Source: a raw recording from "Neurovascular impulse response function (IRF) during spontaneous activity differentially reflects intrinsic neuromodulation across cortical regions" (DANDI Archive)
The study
The authors use widefield imaging of dorsal cortex in awake, head-fixed mice to ask whether the coupling between spontaneous neuronal activity and haemodynamics depends on neuromodulators. Pupil, whisking and body movement track arousal.

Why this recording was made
It is one of many resting-state runs, not chosen for its content, and may be uneventful. The female Thy1-jRGECO1a mouse has EEG electrodes and windows over both hemispheres; anterior is up, though the picture may be rotated or mirrored. Left: jRGECO1a, population neuronal calcium. Middle: GRAB-NE, norepinephrine. Right: total haemoglobin from reflectance (dilating vessels brighten). All show the same field as change from each pixel's clip median, brighter meaning more; black is outside the exposed cortex. Ranges: calcium -5.8 to +10.1% dF/F, GRAB -3.5 to +3.2% dF/F, haemoglobin -2.0 to +2.1 µM. The 54 s excerpt has 181 frames, 0.3 s apart; in the middle and right panels alternate frames are interpolated. No stimulus. Recorded pupil diameter is about 40% of eye diameter at first and 24-27% late (recording median 29). Single cells are not resolved; images are smoothed, fluorescence is corrected for haemoglobin absorption but vessel artefacts can remain, and motion and bleaching are uncorrected. Spatial scale not recorded.

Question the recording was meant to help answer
How do spontaneous calcium, norepinephrine and blood volume vary across cortex and over time, and how are they related?

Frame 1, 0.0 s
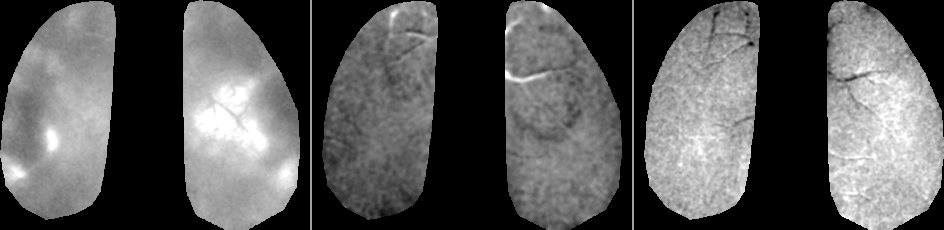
Thy1-jRGECO1a reports calcium mainly in excitatory pyramidal neurons, summed over many cells and their processes in upper dorsal cortex. These neurons are linked locally, across the callosum and with the thalamus, so ongoing activity forms regional, often bilateral patterns without a stimulus. Locus coeruleus axons release norepinephrine widely, and GRAB-NE senses it outside cells. In other work, norepinephrine rises with arousal and can constrict vessels, while local neuronal activity dilates arterioles, raising total haemoglobin about a second later. The recording asks how these influences combine as arousal drifts.

Calcium is now raised across nearly all of both hemispheres: more than 90% of the exposed cortex is over 2% above its clip median. On this shared rise stand stronger foci, a large central territory in one hemisphere, probably somatosensory-parietal, a smaller central patch in the other, and a posterolateral focus in both. The wide pupil, with whisking and body movement above their run medians in these first seconds, suggests an aroused, moving animal; in other work cortex-wide activity and blood signals both rise with arousal (PMC11209646). Haemoglobin is also broadly high in both hemispheres, so its breadth matches the widespread neuronal activity, although one frame cannot separate a response to that activity from a global vascular influence. GRAB-NE is fairly uniform and somewhat below its clip median; bright vessel edges there are probably motion or absorption artefacts.

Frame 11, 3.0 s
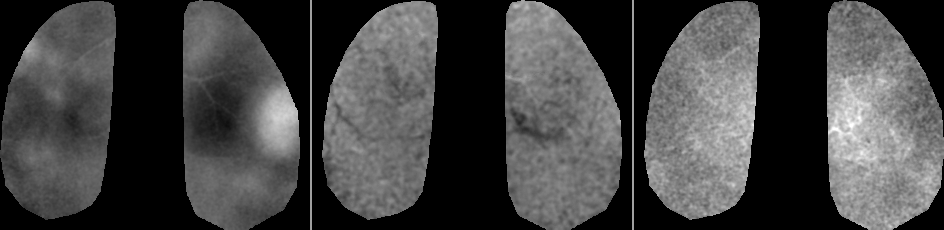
Pyramidal neurons across both hemispheres flare together and then stop, rather than one territory acting alone. Mean calcium dips to 3% at 0.6 s, climbs to 7% at 1.2 s with almost every part of both cortices raised and the two sides nearly equal, and is strongest in central and parietal cortex on both sides. It collapses between 2.1 and 2.7 s. At 3.0 s the central territory is below its median while a lateral patch in one hemisphere turns on, without an equal partner opposite. Shared ascending or thalamic drive probably recruits the whole cortex, with recurrent excitation shaping the foci and inhibition or withdrawn input ending them; a travelling wave is not evident.

Blood volume dips near 1.2 s and peaks near 2.4 s, about 1.2 s after calcium, concentrated over central and medial cortex in both hemispheres with branching vessels standing out. It persists there after calcium has fallen, as expected if activity dilated local arterioles, while the lateral patch has no matching rise yet.

GRAB-NE jumps by about 2.4% between 0.6 and 1.2 s, in tissue away from vessels as well as along them, and is back near its median by 2.4-2.7 s. Coming with whisking, movement and the widest pupil, a norepinephrine pulse is plausible, but displaced vessel edges in the blood signal show that the brain also moved, and the opposite blood change leaves residual absorption possible.

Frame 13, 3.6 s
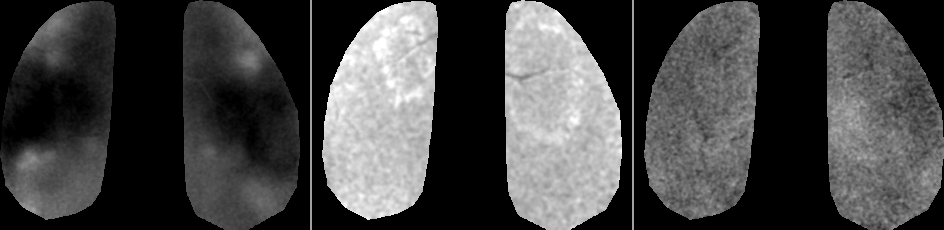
Sensory-parietal pyramidal neurons fall well below their usual activity together in both hemispheres, while extracellular norepinephrine appears to rise across the cortex. The lateral calcium patch fades by 3.3 s as the opposite lateral cortex becomes weakly active, suggesting a delayed, possibly callosal, partner. By 3.6 s both territories lie in a deep, roughly mirrored trough that covers more than half of the exposed cortex, leaving small anterior and posterior foci. This bilateral loss suggests a shared thalamic or neuromodulatory influence, or a synchronous down state, more than local exhaustion.

GRAB-NE rises by about 2% in both hemispheres, most along curved anterior outlines that are fixed in the tissue and probably mark edges of sensor expression. This is consistent with diffuse locus coeruleus release; in other work such release accompanies arousal and breaks up synchronous activity. Its timing is resolved only to about 0.6 s, so cause is unclear. Blood volume falls broadly, with a remnant over the earlier central focus, and the lateral patch still has no clear vascular response. Fading dilation or noradrenergic constriction could contribute, but the opposite GRAB and haemoglobin changes leave residual absorption or motion possible.

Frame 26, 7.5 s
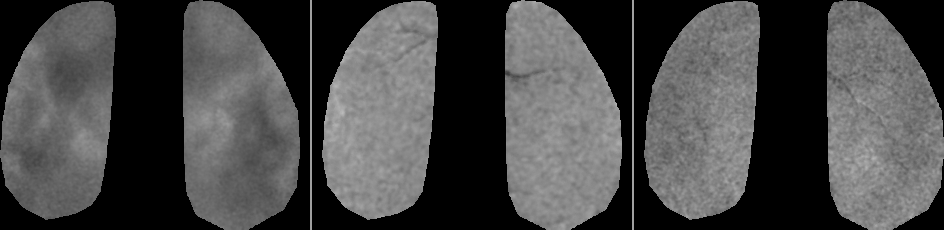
Pyramidal neurons recover from the shared trough, fire together in the two lateral cortices, and fall at once into a deeper shared trough. Weak activity returns near the midline by 4.2 s, and by 5.4 s the lateral territories, probably lateral somatosensory areas, flare almost as mirror images, though harder in one hemisphere, while medial cortex stays low. Within 0.3 s the flare is gone and calcium is more than 2% below its median over about 84% of the cortex, sparing only frontal margins. At 6.0 s the pattern inverts: medial parietal cortex is active on both sides and lateral cortex is low. Only weak, patchy parietal activity remains at 7.5 s. Callosal or common thalamic drive could pair these states, with inhibition or a down state between them.

GRAB-NE falls before the flare, so the norepinephrine rise did not stop bilateral synchrony from returning, and it rises again across the cortex by 6.0 s, after the flare. The anterior curved outlines brighten along their whole length with the rest of the tissue, so sideways brain movement alone does not explain them, although vessels changing from dark to bright leave residual absorption possible.

Blood volume recovers by 4.8 s, mainly in posterior cortex, ahead of the flare. It falls broadly by 6.0 s and shows no lateral rise after the firing, so any local response here was absent or hidden by the global fall.

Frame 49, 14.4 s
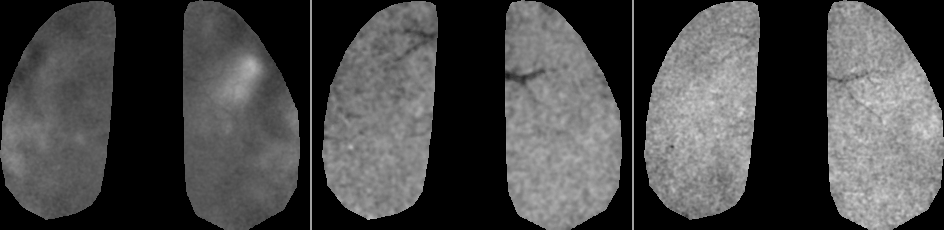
Pyramidal neurons fire repeatedly in lateral cortex, with the two hemispheres alternating more often than matching. One side leads at 7.8 and 8.7 s; at 9.3 s the opposite lateral edge flares while the first side is low, and by 9.6 s the first side is in a deep trough. Firing is more evenly paired at 11.4 and 12.6 s, around a frontal-lateral flash in one hemisphere at 11.7 s. The strongest event comes at 12.9 s, when one lateral-parietal territory flares with only an anterolateral partner opposite. At 14.4 s a compact focus, probably frontal-motor, fires in the hemisphere that was weaker. Cortex thus alternates between shared drive and local recruitment, and callosal pairing is clearly not obligatory.

Blood volume is above its median at 8.4 s, low at 9.0-9.6 s, high across both hemispheres at 10.8 s, low at 12.0 s and high again at 14.4 s. This breadth points to a global vascular influence. At 13.2-13.8 s blood is locally raised in lateral cortex of one hemisphere, 0.6-1.2 s after its firing, a plausible local dilation. The frontal focus has no matching rise yet.

GRAB-NE is high when blood is low, then drops as blood rises, as noradrenergic constriction would predict. However, its vessels darken at 10.8 and 14.4 s, when blood is high, so residual absorption is a strong alternative. At 12.0 s, blood falls without a comparable GRAB rise, weakening a simple norepinephrine explanation.

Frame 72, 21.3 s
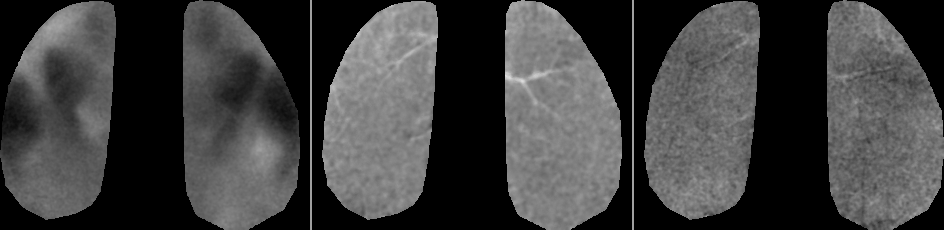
Pyramidal neurons first join in a brief cortex-wide burst, then return to lateral firing and a shared trough. At 14.7-15.0 s central and medial parietal neurons fire strongly on both sides, with paired posterolateral foci and more than 80% of cortex raised; this is one of the broadest events so far. It fades by 15.6 s. Paired anterolateral territories rise at 16.8 s, medial parietal cortex at 17.4 s, and lateral cortex on both sides flares at 18.9-19.2 s. Firing is low at 19.8 s, one anterolateral margin flares alone at 20.4 s, and at 21.3 s lateral and central sensory areas are mirrored lows while a posterior focus persists in one hemisphere. Common thalamic or ascending drive and callosal links, with recurrent excitation ending in a shared down state, would fit.

Blood volume answers two of these events locally. At 15.6 s it is raised over medial parietal cortex on both sides, more in one hemisphere, 0.6-0.9 s after the central burst. At 18.0 s it is raised over both anterolateral territories, about 1.2 s after they fired. The rise near 20.4 s spreads everywhere rather than laterally, so a response to the lateral flare cannot be picked out.

Whole-cortex blood swings within about 1.2 s, with GRAB-NE often opposite and vessels inverting or doubling, suggest movement, pulsation and residual absorption more than norepinephrine pulses.

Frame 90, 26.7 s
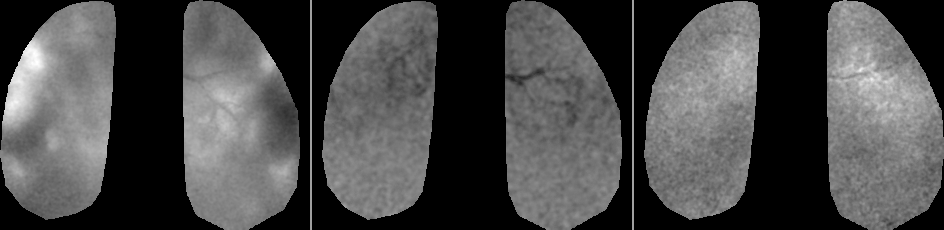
Pyramidal neurons leave the shared trough abruptly, fragment into small assemblies, then enter a stronger but less symmetrical phase. At 21.6 s, one sample after the trough, calcium is raised over about two thirds of cortex, and it is low again by 21.9 s, as if shared drive briefly released both hemispheres. Small frontal, lateral and central foci follow until 24.0 s, with a wider rise in one hemisphere at 23.4 s. At 24.9 s one lateral cortex flares while the opposite hemisphere is active more posteriorly, and medial parietal cortex falls deeply. By 25.2 s frontal-central neurons fire on both sides. At 26.7 s medial cortex is active again and one anterolateral border fires strongly while its opposite lateral counterpart is low. Local inhibition or unequal thalamic input probably overrides callosal pairing here.

Blood volume answers the frontal-central firing: it stands above surrounding cortex in the same areas on both sides from 25.8 s and still does at 26.7 s, 0.6-1.5 s after the neurons fired, a good case for local arteriolar dilation. The lateral flare has no matching response.

GRAB-NE rises broadly at 25.8 s, then falls most where blood rises. Noradrenergic constriction followed by release could fit, but the inverted vessels still favour residual absorption or movement.

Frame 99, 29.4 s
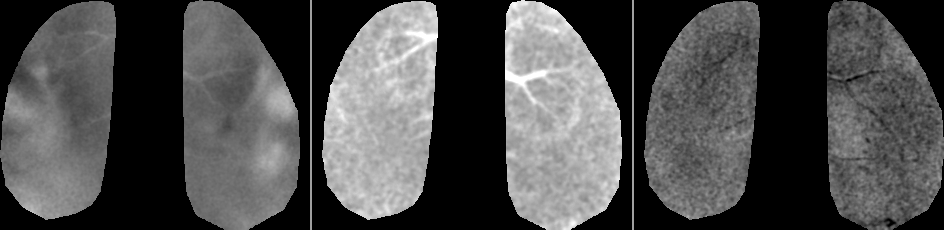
Pyramidal neurons shift from one-sided firing to a bilateral network that widens before lateral drive returns. The anterolateral flare weakens by 27.0 s as medial parietal cortex recruits, more in one hemisphere. By 27.6 s parietal patches are roughly mirrored, with paired anterolateral and posterolateral foci, suggesting distant areas linked by callosal or thalamic input. The foci then merge into a broad rise: at 27.9-28.5 s half to three quarters of the exposed cortex is more than 2% above its median, one of the longer shared active periods since the opening burst. It ebbs by 29.1 s, and at 29.4 s lateral territories fire on both sides, stronger in one hemisphere.

Blood volume rises through this period, first in frontal-central cortex and broadly by 28.2 s, then falls sharply by 29.4 s. Medial parietal cortex holds more blood than its surroundings at 28.8 s, and one hemisphere still does at 29.4 s. This is 1-2 s after the parietal firing, consistent with local neurovascular coupling riding on a global swing.

GRAB-NE is lowest anteriorly near 27.6 s and jumps everywhere by 29.4 s as blood falls. Norepinephrine release with constriction is possible, but the signal is strongest along vessels, again pointing to residual absorption.

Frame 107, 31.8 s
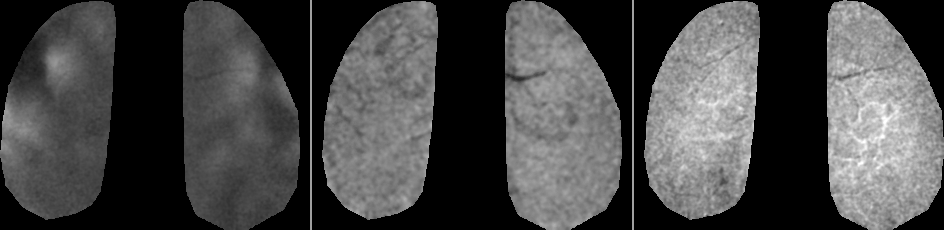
Pyramidal neurons leave lateral firing for a shared trough, then rebound together. After a brief one-sided anterolateral flash at 29.7 s, frontal cortex falls at 30.0 s and lateral cortex becomes deeply quiet in both hemispheres by 30.6 s. At 30.9 s, roughly mirrored central-lateral bands fire, an abrupt release that suggests common thalamic drive or callosal recruitment after a down state. The bands fade by 31.5 s, leaving anterolateral foci that persist more strongly in one hemisphere at 31.8 s.

Blood volume is lowest at 30.0 s, most of all anteriorly, then rises across both hemispheres. By 31.8 s a branching, looped network, probably pial arterioles, stands out in parietal cortex, clearest in one hemisphere, while the large anterior vessel, perhaps a vein, stays dark. Arteriolar dilation about 0.9 s after the rebound fits neurovascular coupling, although the rise began before the rebound and extends beyond the active bands.

GRAB-NE is high while blood is low and falls as blood rises. Waning noradrenergic constriction could contribute, but the inverting vessels favour residual absorption; the anterior outlines brighten as whole rings, so they exaggerate the tissue-wide change rather than show separate release.

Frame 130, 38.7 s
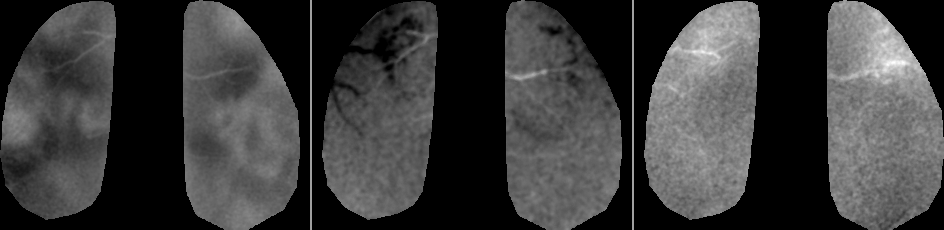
Pyramidal neurons pass activity from lateral sensory to anterolateral, probably frontal-motor, and then parietal networks. Lateral cortex flares on both sides at 33.6-33.9 s, the stronger side changing within one sample. It flares again in one hemisphere at 35.1 s and much harder in the other at 35.4 s, with paired anterolateral foci over mirrored central troughs. By 36.3 s lateral cortex has dropped into a deep bilateral trough while the anterolateral pair strengthens to a peak near 36.6 s; parietal foci take over at 37.5 s, and medial cortex is low on one side again at 38.4 s. Lateral inhibition or withdrawn thalamic input, with callosal pairing, would fit.

Blood volume gives the clearest local coupling so far. It is already raised around both anterolateral territories at 37.2 s and peaks there at 37.8 s, about 0.6-1.2 s after the firing, with branching vessels bright, as the rest of cortex rises too; it is fading by 38.7 s. Arteriolar dilation driven by local activity is likely. Lateral blood also rises modestly at 34.8 s, about 0.9-1.2 s after the first paired flare. The strong lateral event at 35.4 s gets no distinct response, so the response varies between events even in the same cortex.

GRAB-NE falls in these same anterior patches and vessels. Relief of noradrenergic constriction is possible, but residual haemoglobin absorption is likelier; the large vessels brightening with calcium's at 38.7 s suggest movement too.

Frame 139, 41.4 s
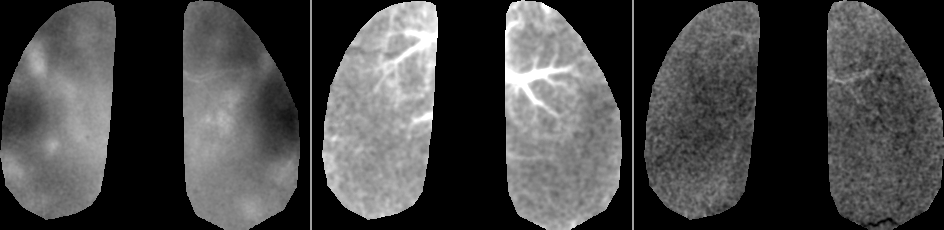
Pyramidal neurons move from a one-sided parietal burst, through a brief frontal and medial rise, into a state where medial cortex is active and lateral cortex is suppressed. A curved parietal band fires in one hemisphere at 39.0 s while the other lies in a broad trough. At 39.3 s anterolateral and medial cortex rise on both sides around a deep lateral low in one hemisphere, and by 39.6 s both lateral cortices are low. After a widespread trough at 40.5 s, broken by a small lateral flash on one side and a weaker one opposite at 40.8 s, lateral troughs flank broad medial parietal activity at 41.4 s. Shared thalamic withdrawal or inhibition of lateral sensory areas is probable, since medial neurons keep firing.

Blood volume stays near its median from 39.6 to 40.8 s, with only frontal cortex still raised from the preceding anterolateral response, so the parietal burst and the 39.3 s rise have no clear parietal vascular answer. By 41.4 s blood has fallen throughout.

GRAB-NE swings high, low and high again. The drop of nearly 2% to 40.2 s happens with blood almost unchanged, so it is not simply the mirror of blood volume, whereas the rise to 41.4 s does accompany falling blood and peaks along medial vessels. Those vessels match their haemoglobin contrast at 41.4 s yet oppose it at 39.6 s, suggesting movement as well as residual absorption.

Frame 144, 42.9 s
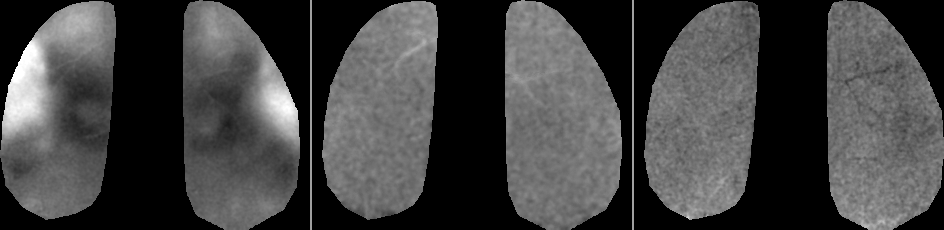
Pyramidal neurons in the two lateral cortices jump into one of the strongest paired flares so far. The medial activity wanes by 41.7 s, and weak patches then gather into a central focus, stronger in one hemisphere, that peaks at 42.6 s while both anterolateral margins are deeply low and lateral cortex lies near its median. Within 0.3 s the pattern inverts: lateral cortex fires on both sides to about 8-9%, frontal cortex rises moderately, and central-parietal cortex drops into mirrored troughs. So abrupt a bilateral switch suggests a common thalamic volley, or orofacial or whisker input, with inhibition or lost drive suppressing central areas; the anterolateral margins, at least, may be released from a down state. The small late pupil suggests low arousal, which could favour such synchrony; in other work, interhemispheric correlation between barrel cortices is higher in quiet wakefulness than during whisking (PMC8253780).

Blood volume has recovered to near its median by 42.0 s, before the flare, so the flare did not cause that recovery; any local dilation is not yet due.

GRAB-NE falls over the same period and shows no surge at the flare. Its vessels flip from bright to dark and faintly back, so the earlier high remains doubtful as norepinephrine release.

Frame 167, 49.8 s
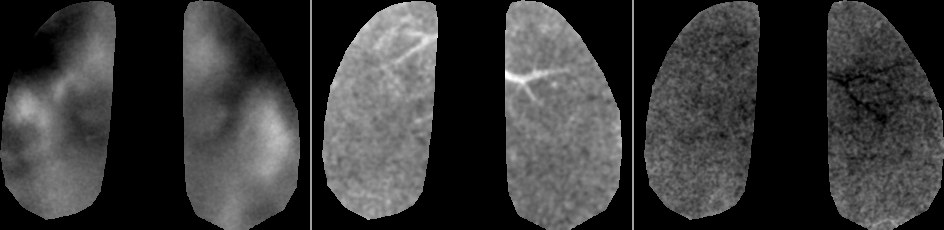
Lateral cortex now shows the vascular response that its strong paired flare was expected to produce. By 43.8 s, about 0.9 s after firing began, blood volume is locally raised over the lateral territories of both hemispheres, and it remains raised there at 44.4 s as a broader rise joins it. Local arteriolar dilation is likely, so a strong flare in this cortex can drive its vessels. Lateral neurons fire again on both sides at 44.7 s and harder on one side at 45.0 s, where blood is still above its surroundings at 45.6-46.2 s.

A mainly one-sided lateral flare at 46.2 s is followed only by a return of blood toward its median at 47.4 s. Cortex then swings as a whole: at 47.7 s calcium is more than 2% below its median over two thirds of the field, and 0.3 s later more than 2% above it over a similar area, suggesting common thalamic or ascending drive releasing both hemispheres from a shared down state. No clear blood rise follows this rebound; blood sinks to a deep low at 49.8 s, when anterolateral cortex is low on both sides while more posterior lateral and frontal-medial neurons fire.

GRAB-NE darkens over lateral cortex at 43.8-44.4 s, where blood rises, favouring residual absorption. It is raised at 49.2 s but back near its median by 49.8 s, when blood is lowest, so a simultaneous norepinephrine rise does not explain that low, although a delayed constriction could.

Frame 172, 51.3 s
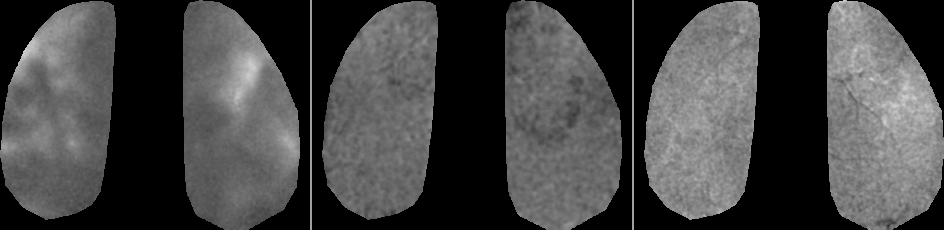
Pyramidal neurons break their paired posterolateral firing into one-sided and smaller assemblies, and local vessels appear to answer the stronger side. One lateral cortex flares at 50.1 s while its counterpart goes quiet. By 50.7 s small anterolateral and posterolateral foci are roughly mirrored around lateral troughs, and at 51.3 s an elongated frontal-central group fires in one hemisphere while the opposite anterolateral margin is active. Callosal or thalamic pairing probably returns only briefly before local recruitment dominates.

Blood volume recovers first in posterolateral cortex by 50.4 s, then rises most by 51.0 s in the hemisphere that flared, about 0.9 s later, with fine looped vessels, probably pial arterioles, brightening. This fits local dilation on a global upswing, since the rise also extends beyond the flare.

GRAB-NE falls, consistent with waning noradrenergic constriction, but its main vessel flips to dark and its darkest patches at 51.3 s lie where blood rose, favouring residual absorption.

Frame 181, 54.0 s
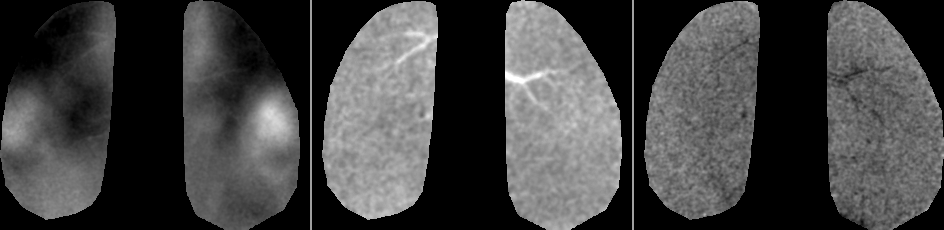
Pyramidal neurons pass from a paired frontal burst through a broad network back to bilateral lateral firing. A posterolateral focus at 51.6 s gives way within 0.3 s to an intense anterolateral flare on both sides, about 10% at its peaks and probably frontal-motor. At 52.2-52.5 s calcium is raised over more than half the cortex, strongest in medial parietal areas, and then falls back. At 53.4 s lateral cortex flares, harder in one hemisphere, and by 53.7 s both sides fire strongly over low central-parietal cortex. By 54.0 s the first side has dropped while its counterpart persists and shifts posteriorly, and anterolateral cortex is deeply low on both sides. Common thalamic drive with unequal strength and decay could explain this as well as a callosal relay, with inhibition or withdrawn input suppressing frontal areas.

Blood volume is near its median at 52.2 s, then rises locally over both anterolateral territories at 52.8-53.4 s, 0.9-1.5 s after they fired, as local arteriolar dilation would predict. It falls again broadly at 54.0 s. Dilation to the last lateral flare is not yet due, so the clip ends without testing it.

GRAB-NE rises at 52.2 and 54.0 s as blood falls, peaking along vessels that are dark in haemoglobin. Swings within about 0.6 s look too fast for noradrenergic constriction; residual absorption, movement or undersampled pulsation is likelier.

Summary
Pyramidal neurons, linked locally, across the callosum and with the thalamus, generated changing activity without a stimulus. It began with a cortex-wide bilateral burst (0-2.4 s), strongest in central-parietal cortex, when whisking, body movement and pupil were at or near their highest. It then switched, typically within a second, between lateral flares (5.4, 18.9, 33.6, 42.9 s), one-sided foci (14.4, 50.1 s), anterolateral pairs (16.8, 36.6, 51.9 s), brief rises over much of cortex (15.0, 28.5, 48.0, 52.2 s) and shared troughs (3.6, 5.7, 30.6, 47.7 s). Homologous areas were correlated without a consistent leader, though lateral cortex often fired unequally. Recurrent excitation, inhibition and common thalamic drive probably shape these switches.

Arterioles probably answered many bursts locally about 0.6-1.5 s later: central (2.4 s), parietal (15.6 s), anterolateral (18.0, 37.8, 52.8 s) and lateral (43.8 s). Broad blood swings hid others.

GRAB-NE changed mostly across the whole cortex, often opposite to blood volume, and drifted down as the pupil narrowed. Diffuse locus coeruleus release could contribute, but residual absorption, movement and bleaching cannot be excluded. Strong paired firing continued throughout.

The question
This movie answers the question partly. Calcium combined shared rises and troughs with sharply regional patterns. Blood volume varied mainly as broad swings (high at 14.4 s, low at 30.0 and 49.8 s), but beneath them it followed local calcium: with whole-cortex averages removed, blood in a patch correlated with earlier calcium best at 0.9 s (r about 0.3, near zero without a lag). Four other sensor recordings show a similar lag. Local activity therefore explains a modest but consistent part, not the 35.4 s lateral flare or most global swings.

GRAB-NE was nearly uniform and opposed blood at no lag (r about -0.5), more strongly when blood led by 0.6 s than when GRAB led, which argues against fast noradrenergic constriction as the main cause. A mutant-sensor control from another mouse opposes blood more weakly despite larger blood swings, so absorption alone is not proven either. GRAB followed pupil over the clip (r about 0.7), but less after removing the trend, and the mutant also follows pupil; slow norepinephrine change is plausible, not shown. GRAB had no clear relation to calcium after the opening burst. One short clip cannot show whether norepinephrine alters coupling.

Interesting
First, some lateral flares accompany low central or parietal cortex, most sharply at 42.6-42.9 s, but only about half of the strong ones do. Inhibition or thalamic switching could make sensory networks compete. I am confident of the clearest cases, less so of a rule. Aligning whisking and orofacial video, recording inhibitory neurons and silencing thalamus would test it.

Second, the same lateral cortex got no distinct blood response after 35.4 s but a bilateral one after 42.9 s. Flare extent, pairing, initial vessel tone or the global swing might set coupling. I am fairly confident the responses differ. Matching many flares by size and prior blood volume, and imaging arteriole diameter, would test this.

Third, cortex sometimes flips from a shared trough to a shared rise in 0.3 s (21.3-21.6, 47.7-48.0 s), yet the second rebound brought no clear blood rise. A common thalamic or ascending volley could release both hemispheres, too briefly to dilate vessels or against an ongoing constriction. I am confident of the flip, not of its cause. Thalamic recording, the simultaneous EEG and averaging such flips across the run would help.

